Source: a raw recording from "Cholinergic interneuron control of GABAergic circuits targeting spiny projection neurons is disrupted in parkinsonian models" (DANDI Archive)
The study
The authors ask how striatal cholinergic interneurons, which release acetylcholine, act on GABAergic circuits targeting spiny projection neurons, and compare healthy mice with mouse models of Parkinson's disease.

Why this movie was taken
It is one of many repeated trials collected to compare electrically evoked acetylcholine release between control and Parkinson's-model mice. This is a control male C57BL/6 mouse (mouse 2, slice 2, field 3, trial 3): striatum in a living 280 µm sagittal brain slice, two-photon imaging at 920 nm. GRAB-ACh3.0 is a membrane sensor that brightens when it binds extracellular acetylcholine. Left: fluorescence, fixed contrast. Right: change relative to the 3 s before the pulse (dF/F), from -20% (black) to +150% (white). The field is a disc 50 µm across; corners and central dot are unscanned. The clip runs 0 to 7.244 s, 142 frames, about 51 ms apart. One electrical pulse is logged at 4.95 s, from a bipolar electrode outside the field. Frames are smoothed over 3 frames and in space (more strongly on the right), which blurs onset and fine detail; fine flicker is photon noise. Motion and bleaching are uncorrected. Only about 2.3 s follow the pulse. Any drug present in this trial is not stated. The recording was not chosen for what it shows and may be uneventful.

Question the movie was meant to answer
Does extracellular acetylcholine signal change around a single electrical pulse in control striatum, and if so when, where and for how long?

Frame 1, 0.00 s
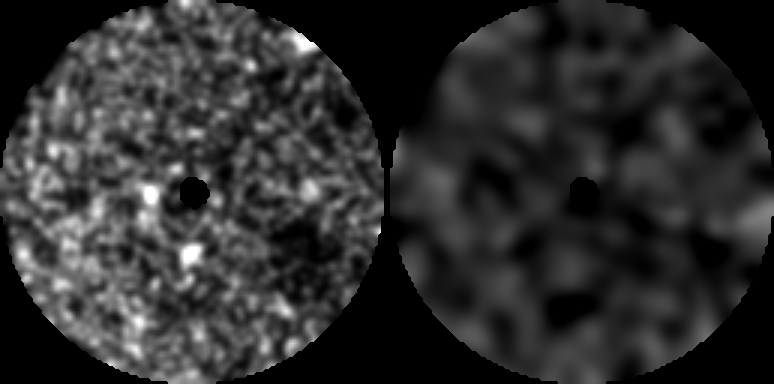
The tissue is striatal neuropil, a tangle of spiny projection neuron dendrites, axons and glia threaded by the dense axonal arbors of sparse cholinergic interneurons. In slices these interneurons usually fire spontaneously, releasing acetylcholine that acts on muscarinic receptors and on nicotinic receptors on dopamine axons and some GABAergic interneurons, until acetylcholinesterase destroys it within milliseconds to tens of milliseconds. GRAB-ACh3.0, built on a muscarinic receptor scaffold, reports the acetylcholine that reaches the membranes carrying it. The pulse at 4.95 s should drive cholinergic axons directly, testing how much transmitter they release and how long the sensor stays occupied.

For now the tissue is unstimulated. Sensor-bearing membranes give a fine mesh across the field, with a few brighter spots that could be dense membrane, sensor aggregates or autofluorescence. A dim patch several micrometres across, below and to one side of the centre, is probably a sensor-poor soma or fibre bundle. Relative to the pre-pulse baseline, the sensor signal is low and patchy, with no field-wide rise. One stronger patch at the edge beside the dim region could be a local spontaneous release event, but photon noise over few photons explains it equally well, and a single frame cannot separate them.

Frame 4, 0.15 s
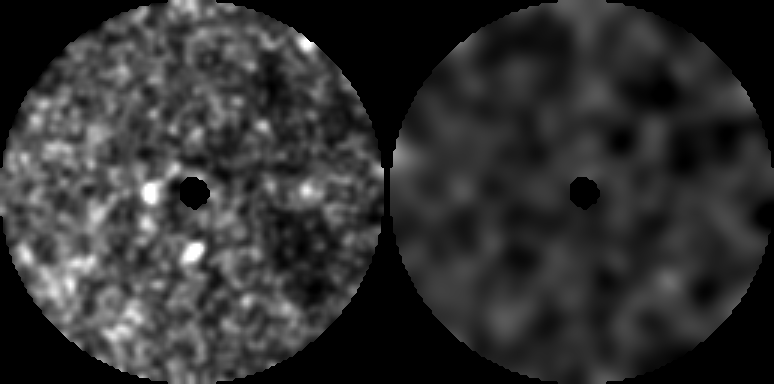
The striatal tissue stays at rest, with no sign of coordinated acetylcholine release: averaged over the field, GRAB-ACh3.0 sits steadily about 7 to 9% above the pre-pulse baseline, and its weak patches shift between neighbouring frames. The stronger patch at the edge beside the dim region shrinks and is largely gone by 0.15 s. That weakens the case for a spontaneous release event. In other slices of this study the sensor takes 0.15 to 0.3 s to lose half of an evoked signal, so a true transient would probably have lingered, unless we caught only its tail. Photon noise carried over by the three-frame smoothing would fade about this fast.

The brightest spots and the dim patch hold their places, so they are tissue structure or fixed sensor deposits rather than release. Cholinergic interneurons may still be firing tonically here. The small shared offset could be tonic acetylcholine or simply sensor that the laser has not yet bleached, and its size alone does not tell which.

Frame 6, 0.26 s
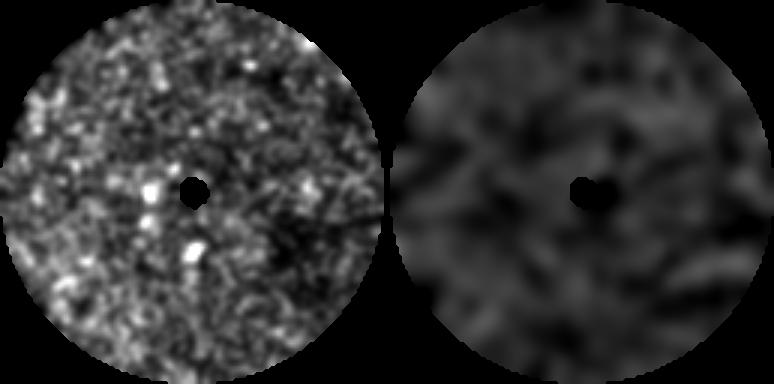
The striatal neuropil is still at rest, and nothing here looks like coordinated acetylcholine release: the field-averaged GRAB-ACh3.0 signal stays level, about 7 to 8% above the pre-pulse baseline. A weak elongated band of higher signal appears at 0.26 s across the dim, sensor-poor region and toward the field edge. A cholinergic axon releasing at several varicosities could in principle give such a shape. However, the band is faint, has only just appeared, and lies where baseline fluorescence is low, so a few extra photons make a large fractional change. Other faint streaks and dark patches at this moment curve around the centre in a similar way, which points to noise spread along the scan path, or slight movement, rather than to an axon. A real release event should persist at the same place over the next several frames, given the sensor's slow decay.

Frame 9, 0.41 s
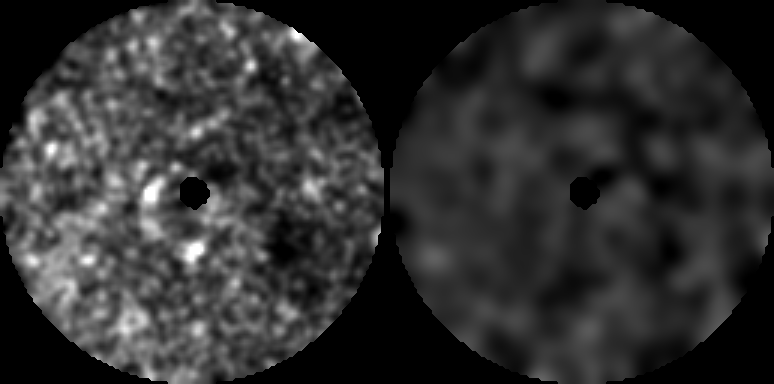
The striatal neuropil remains unstimulated and shows no coordinated acetylcholine release, since the field-averaged GRAB-ACh3.0 signal stays level, still about 8% above the pre-pulse baseline. The elongated band beside the sensor-poor region holds through 0.31 and 0.36 s, then breaks up and is mostly gone by 0.41 s. That lifetime of about 150 ms matches the three-frame smoothing, whereas sensor that had bound acetylcholine would probably keep about half of its signal for 0.15 to 0.3 s, as it does in other slices of this study. A weak, brief release cannot be excluded, but noise in a region of low baseline fluorescence is the simpler reading.

The two bright spots beside the centre join into an arc by 0.36 s. Membrane would not remodel into that shape so quickly, and the arc follows the scan's curvature, so it is probably scan-path noise or slight movement rather than an axon lighting up. Tonic interneuron firing could still contribute to the steady level.

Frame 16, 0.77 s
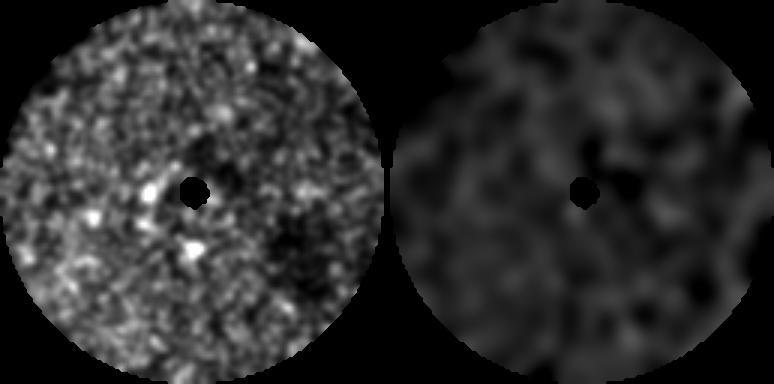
The unstimulated neuropil loses part of its shared GRAB-ACh3.0 signal: the field average holds near 9% above the pre-pulse baseline at 0.62 to 0.67 s and is down to about 4% by 0.77 s. A pause in cholinergic interneuron firing could lower tonic acetylcholine across the field like this. But other slices of this study also lose several per cent over about their first second of scanning, without any stimulus, so bleaching or settling of the sensor under the laser is the likelier main cause, with noise steepening this step. No coordinated release is visible.

A dark, branching track beside the centre at 0.46 s looks like a process losing signal, but it is gone by 0.62 s, and dark patches of a different shape appear nearby by 0.72 s. Noise in this dimmer part of the field is more likely than local loss of acetylcholine. The arc beside the centre breaks back into separate spots by 0.62 s, supporting noise or slight movement over an activated axon.

The sensor-poor patch persists, roughly 10 µm across. That size would suit a spiny projection neuron soma, whose interior carries little surface sensor, though a fibre bundle remains possible.

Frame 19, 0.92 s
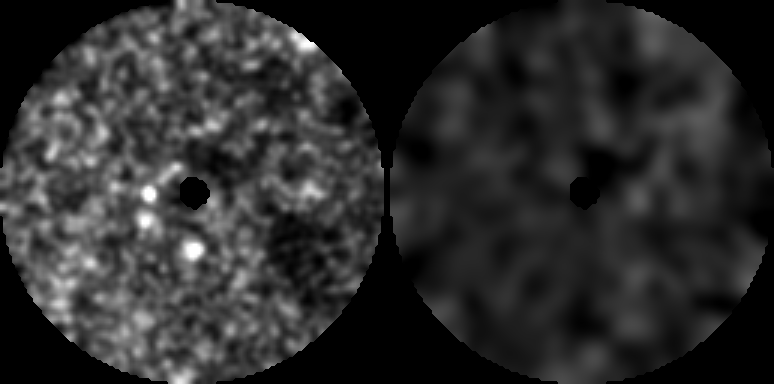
The striatal neuropil remains at rest, with no coordinated release: the field-averaged GRAB-ACh3.0 signal has dropped to about 3 to 4% above the pre-pulse baseline and stays there. A slightly raised, ill-defined area appears at 0.87 s in the neuropil between the centre and the edge, on the same side as the sensor-poor patch, and has changed shape by 0.92 s. Release from overlapping cholinergic varicosities could produce a diffuse patch like this, since acetylcholine can spread a few micrometres before acetylcholinesterase destroys it. But the change is no larger than the flicker elsewhere and is only two frames old, so noise is the safer reading unless it persists and then decays smoothly.

Low signal keeps recurring just beside the centre, where raw fluorescence is also weak. Its outline shifts from frame to frame, so few photons or slight tissue movement explain it better than a local loss of acetylcholine.

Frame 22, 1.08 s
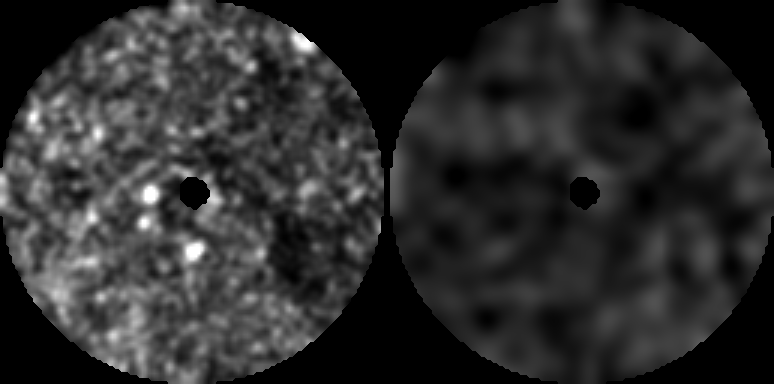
The striatal neuropil is still at rest, with the field-averaged GRAB-ACh3.0 signal steady about 3 to 4% above the pre-pulse baseline and no sudden shared rise. The ill-defined raised area between the centre and the edge shrinks to scattered patches by 1.03 s instead of decaying smoothly in place, so it was probably noise rather than release from overlapping cholinergic varicosities.

The low patch beside the centre is also gone by 1.03 s, and slightly raised signal borders the centre there by 1.08 s. A real drop in tonic acetylcholine would be unlikely to reverse in so small a spot while the surrounding neuropil stayed flat. Faint streaks now cross the sensor-poor patch, as an earlier band did, and low baseline fluorescence again explains them best.

The bright spots keep their positions, so the tissue has not drifted much. These local fluctuations are large, but they largely cancel when the whole field is averaged, so a response shared by the neuropil could be much smaller than the flicker and still be detectable.

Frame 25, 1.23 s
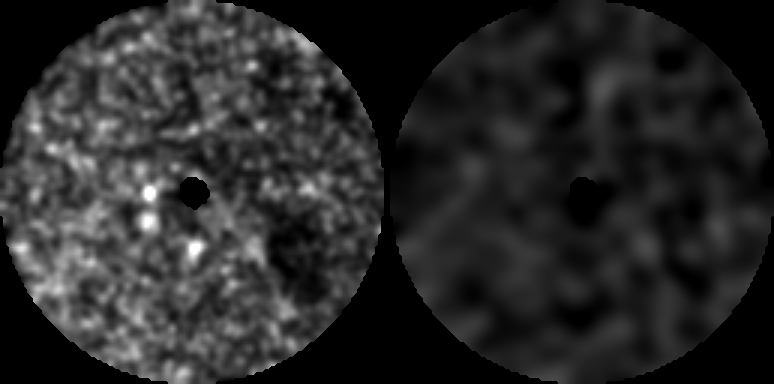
The striatal neuropil stays unstimulated while the field-averaged GRAB-ACh3.0 signal completes its early decline, from about 4% above the pre-pulse baseline at 1.08 s to just below it at 1.23 s. Other slices of this study sag in a similar way over the first second or so, so bleaching of the sensor explains this better than a fall in tonic acetylcholine. The raised signal bordering the centre shrinks by 1.18 s and gives way to a low patch at 1.23 s. Swinging both ways in the same small spot within about 150 ms is hard to explain by acetylcholine release followed by this sensor's slow decay.

A faint streak runs from the neuropil toward the centre by 1.23 s, growing from a patch seen at 1.18 s. Unlike earlier arcs, it does not follow the scan's curve, so a cholinergic axon is conceivable, but it is no stronger than the surrounding flicker.

A bright spot at the field edge fades by 1.18 s, while one of the pair beside the centre brightens. The inner spots hold their positions, so noise or a slight focal shift is likelier than a change in acetylcholine.

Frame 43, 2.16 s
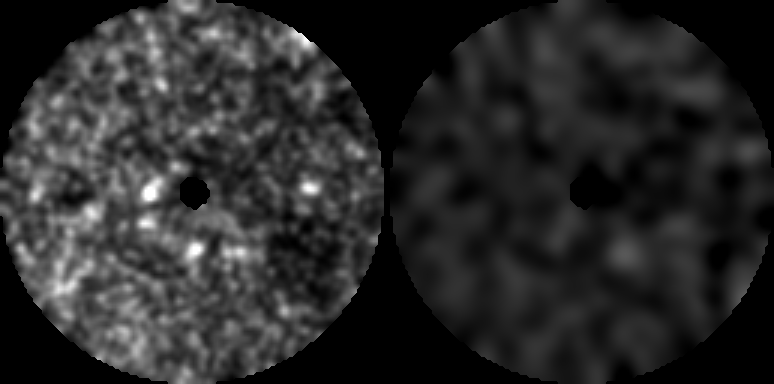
The striatal neuropil stays at rest through 2.16 s, with the field-averaged GRAB-ACh3.0 signal within a few per cent of its baseline. It lifts briefly to about 5% at 1.44 to 1.49 s and is back near 1% by 1.59 s. Cholinergic interneurons in slices often fire a few times per second, so a small spontaneous release is conceivable, but the lift is patchy, falls faster than bound sensor usually dims, and has brief counterparts in other recordings of this study. Noise is the safer reading. Scattered, unsynchronised release is otherwise averaged into the tonic level or too small to see, unlike the synchronous release a pulse should drive.

The streak seen at 1.23 s curls by 1.39 s, is faint at 1.54 s and gone by 1.70 s. It outlasts the three-frame smoothing, so weak local release remains possible, but its changing shape and flicker-level strength favour noise. At 1.85 s, raised and lowered signal sit side by side at the centre, as slight movement or noise would produce.

A compact spot beyond the centre, near the sensor-poor patch, is clear at 1.85 and 2.16 s but not at 2.00 s, too intermittent for sustained sensor binding.

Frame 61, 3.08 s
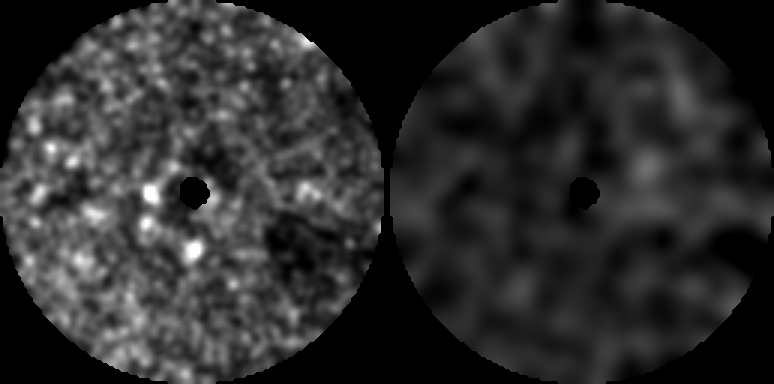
The striatal neuropil remains at rest through 3.08 s, with the field-averaged GRAB-ACh3.0 signal within about 2% of its baseline until a small lift to 3 to 4% at 3.03 and 3.08 s. The lift is patchy rather than shared by the whole field and has only just appeared, so it could be noise or a weak spontaneous release, and its decay will help tell. A straight streak running outward from the centre at 2.31 s is the most axon-like shape so far, but it is gone by 2.47 s. If acetylcholine had bound along a cholinergic axon, this sensor's slow decay should have left much of the signal 150 ms later, so noise is likelier. The compact spot near the sensor-poor patch also fails to persist, and a new one at 3.08 s is too recent to judge.

Since 1.95 s these frames have belonged to the baseline window itself, so their average is near zero by construction. The frames before 0.7 s ran about 8% higher, a sag that probably reflects bleaching, since other slices of this study show it too, though a slow fall in tonic acetylcholine could hide within it. The sensor-poor patch and the brightest spots stay in place, so the tissue has moved little.

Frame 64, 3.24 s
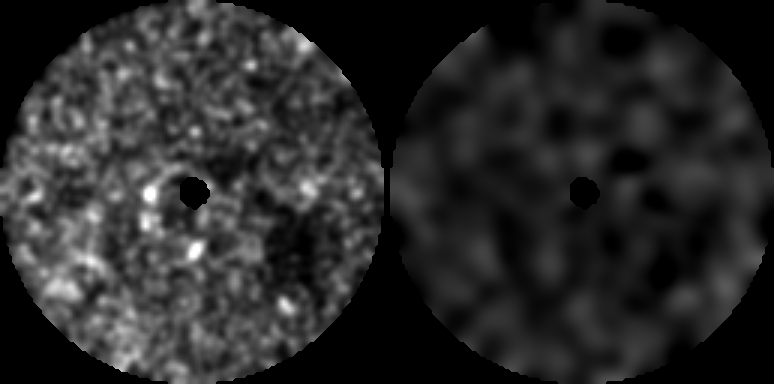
The striatal neuropil stays at rest, with GRAB-ACh3.0 near its baseline and no shared rise, so acetylcholine shows no detectable net change. The compact spot at 3.08 s smears into a fainter streak at 3.13 s and has dispersed by 3.19 s. Acetylcholine diffusing away from a varicosity could spread a signal, but sensor that had bound it should keep glowing where it was, so this candidate also looks like noise.

The low signal at the field edge beside the sensor-poor patch recovers over the same 100 ms or so, while another low spot forms near the centre, where raw fluorescence is weak. Opposite changes a few micrometres apart do not suit a pause in cholinergic firing, which should lower tonic acetylcholine more broadly. A bright spot appears below the sensor-poor patch at 3.24 s without a matching strong fractional rise, so it is not yet evidence of release.

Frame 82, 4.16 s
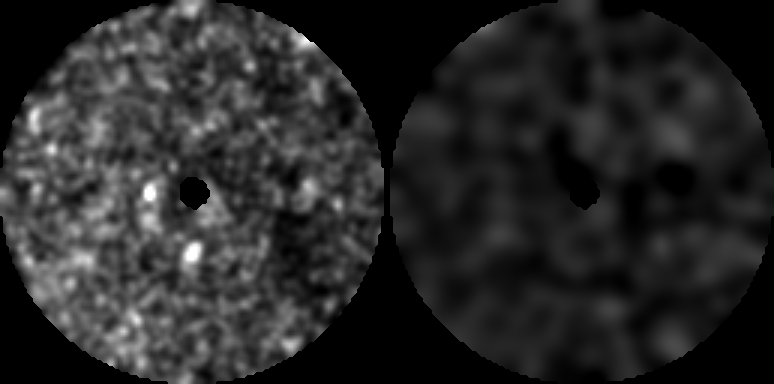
The striatal neuropil stays at rest through 4.16 s, with GRAB-ACh3.0 near its baseline and no shared rise or fall. Any tonic release from cholinergic interneurons therefore still appears balanced by acetylcholinesterase breakdown, as far as this sensor can resolve. The bright spot below the sensor-poor patch at 3.24 s is gone by 3.39 s, too fast for sensor that had bound acetylcholine.

The most noticeable changes are compact dips between the centre and the sensor-poor patch, at 3.39, 3.70 and 4.16 s, each in a different place. A pause in cholinergic firing should dim the sensor gradually and over a wider area, so few photons in this weakly fluorescent region explain them better.

The lower of the two spots beside the centre fades after 3.70 s while its neighbour stays bright. With no clear matching fractional drop, a slight focal shift or noise is likelier than local loss of acetylcholine.

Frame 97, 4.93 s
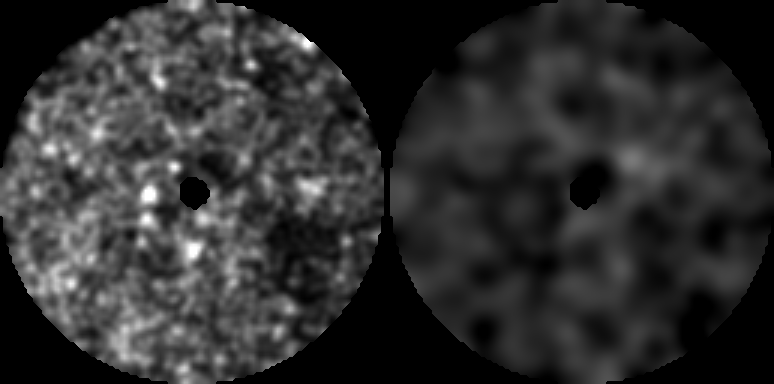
The striatal neuropil stays at rest until about 4.88 s, when the field average still sits about 1% below baseline; then GRAB-ACh3.0 jumps to about 7% above it at 4.93 s, well beyond the 1% or so by which the field average fluctuated before. The logged pulse comes at 4.95 s, but the smoothing blends this frame with the next, and part of this frame's own scan probably falls after the pulse. The jump is therefore most likely the leading edge of evoked acetylcholine release, not release before the stimulus. The rise is larger near the centre (about 11%) than at the rim (about 4%). Other fields in this study show the same centre-first lead, so it probably reflects the order of scanning rather than acetylcholine spreading outward.

The brightest part lies just beyond the centre, next to a dip in signal and in weakly fluorescent neuropil, so it is not yet a release hotspot. Before this, a broad patch over the sensor-poor region at 4.32 s is gone by 4.42 s, and an axon-like streak beside the centre at 4.68 s is gone by 4.83 s. Both vanish too quickly for this sensor's slow unbinding, so neither is convincing spontaneous release.

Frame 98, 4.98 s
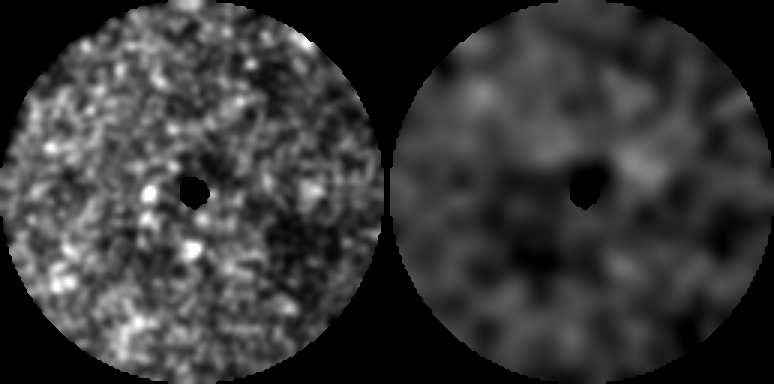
The striatal neuropil is responding to the pulse: the field-averaged GRAB-ACh3.0 signal climbs from about 7% at 4.93 s to 17% above baseline at 4.98 s, larger than any fluctuation seen before the pulse. The gain is broadest in the neuropil on the side of the centre away from the sensor-poor patch, where separate areas merge into a raised zone many micrometres wide that locally exceeds 50%. A single shock can fire many cholinergic axons at once, so their overlapping varicosities would release acetylcholine together within milliseconds, while sensor binding lags behind. A rise this fast, this widespread and this closely tied to the stimulus fits such synchronous release and is hard to explain by photon noise or drift.

The rise is uneven. The neuropil around the bright spots beside and below the centre stays at or below baseline, so varicosity density or responsive sensor could be lower there. The spot just beyond the centre persists and brightens slightly, to nearly 60%, though it lies where baseline fluorescence is low and smoothing makes neighbouring frames share data.

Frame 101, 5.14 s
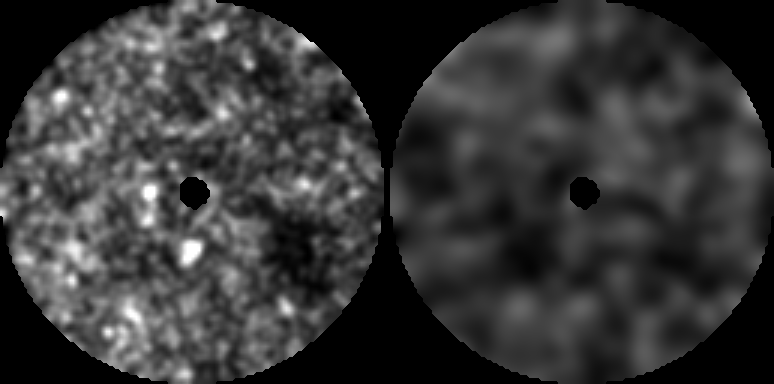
The striatal neuropil reaches the peak of its response at about 5.04 s, within 0.1 s of the pulse: the field-averaged GRAB-ACh3.0 signal tops out near 19% above baseline, then slips to 18% at 5.09 s and 15% at 5.14 s. The rise is many times the fluctuation of the field average before the pulse and is present over most of the field, so evoked acetylcholine release is well supported. A brief, synchronous discharge of cholinergic axons would do this, with acetylcholinesterase ending the transmitter pulse quickly while bound sensor dims more slowly. In other work on striatal slices, inhibiting that enzyme prolongs GRAB-ACh3.0 signals evoked by a single pulse (PMC13449880).

The response is uneven. Neuropil toward the field edge, on the side away from the sensor-poor patch, reaches 50 to 70% at 5.04 s and then softens. Another raised zone lies toward the edge beyond the bright spots, at about 40%. The spot just beyond the centre loses contrast but stays about 35% above baseline. Neuropil around the bright spots, roughly 10 µm wide, does not rise at all, perhaps because it holds few varicosities or material that does not sense acetylcholine. The dark arc at 5.14 s follows the scan's curve and is probably noise.

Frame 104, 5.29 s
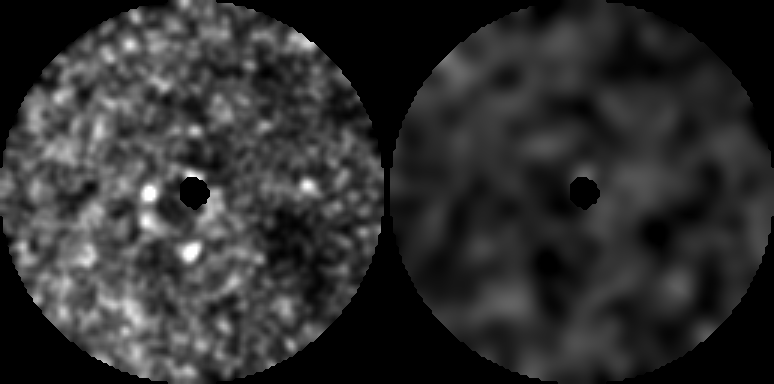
The striatal neuropil is losing its response to the pulse: the field-averaged GRAB-ACh3.0 signal falls to 11% at 5.19 s, 8% at 5.24 s and 7% at 5.29 s, less than half its peak about 0.2 s after the maximum but still clearly above the pre-pulse level. Cholinergic axons therefore released briefly, and with acetylcholinesterase probably removing the transmitter within the first few frames, this decline mainly shows acetylcholine leaving the sensor. Other control slices in this study lose half of their evoked signal in 0.15 to 0.3 s, so this decay is ordinary rather than unusually fast.

The fading is patchy, but the parts that rose most remain the highest, which suggests the unevenness is partly real and not only photon noise. The raised zone toward the field edge away from the sensor-poor region breaks up, with a dip inside it at 5.24 s. The zone beyond the bright spots holds on longest, still near 35 to 40% at 5.24 and 5.29 s. A compact spot next to the sensor-poor patch is clear in the same frames, but its late, isolated appearance does not suit release synchronised by the pulse. The dips near the centre and sensor-poor patch shift between frames, so they probably reflect few photons.

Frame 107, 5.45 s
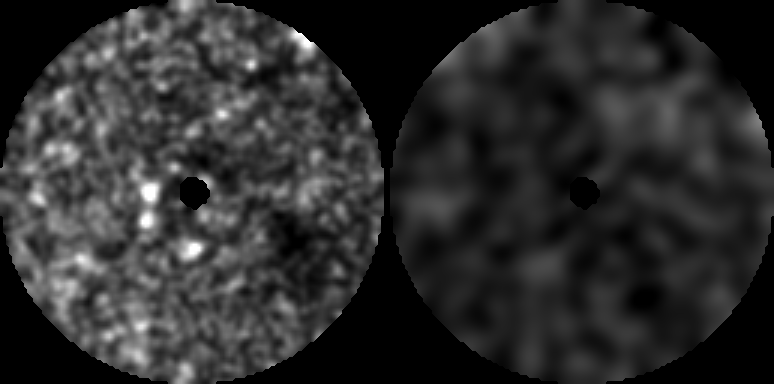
The striatal neuropil is still clearing the last of its response: the field-averaged GRAB-ACh3.0 signal lingers near 7% above baseline at 5.34 and 5.39 s and is down to 4% at 5.45 s, half a second after the shock. Acetylcholine has left most of the sensor, but not all of it. No second field-wide rise appears, which argues against prolonged firing or delayed, widespread release from cholinergic axons. The short plateau near 7% could be noise on the falling signal or a little continuing release.

A branching patch strengthens at 5.34 and 5.39 s in the neuropil between the centre and the edge, on the sensor-poor patch's side but away from the patch itself, then splits by 5.45 s. This neuropil had already responded to the pulse by 25 to 30%, had faded to about 15%, and now climbs to about 40%. A local second release is possible, but fluorescence is weak there and unstimulated frames contain excursions nearly as strong, so noise added to the fading response is likelier. The compact spot beside the sensor-poor patch fades by 5.39 s, and the nearby dip grows and then breaks up; neither behaves like slow unbinding.

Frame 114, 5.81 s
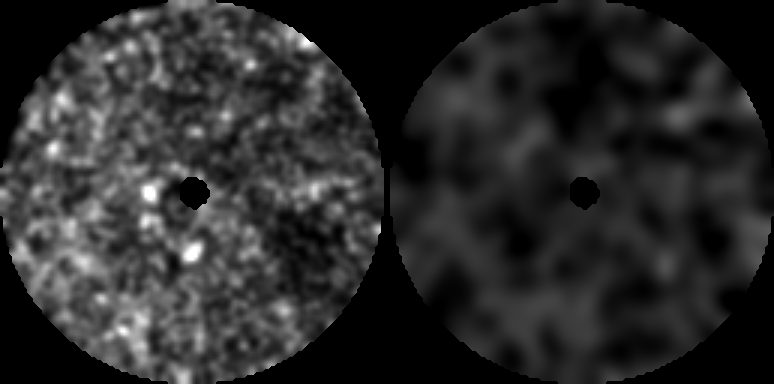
The striatal neuropil returns to its pre-pulse level in this interval: the field-averaged GRAB-ACh3.0 signal is below 2% by 5.50 s and about 0.5% at 5.65 s, so the response lasted roughly 0.6 s and no delayed, field-wide rise follows through 5.81 s. There is also no shared undershoot. In other work, a single evoked spike can be followed by a pause of about 0.6 s in cholinergic interneurons, carried by an intrinsic Kv1 potassium current and promoted by dopamine through D2 receptors (PMC12187130). Such a pause should lower tonic acetylcholine broadly, but here dips come and go in separate places and the field average does not fall below baseline by more than its noise of about 1%. Either few interneurons paused, or tonic acetylcholine contributes too little sensor signal for its loss to show, or the tail of the evoked signal masks a dip.

The local rises do not behave like release either. An edge spot peaks at 5.50 s and weakens by 5.55 s, and a patch bordering the centre at 5.65 and 5.70 s is nearly gone by 5.75 s, faster than bound sensor should dim. The lower of the paired spots beside the centre fades around 5.65 s and partly returns by 5.81 s, which suits noise or slight focal movement.

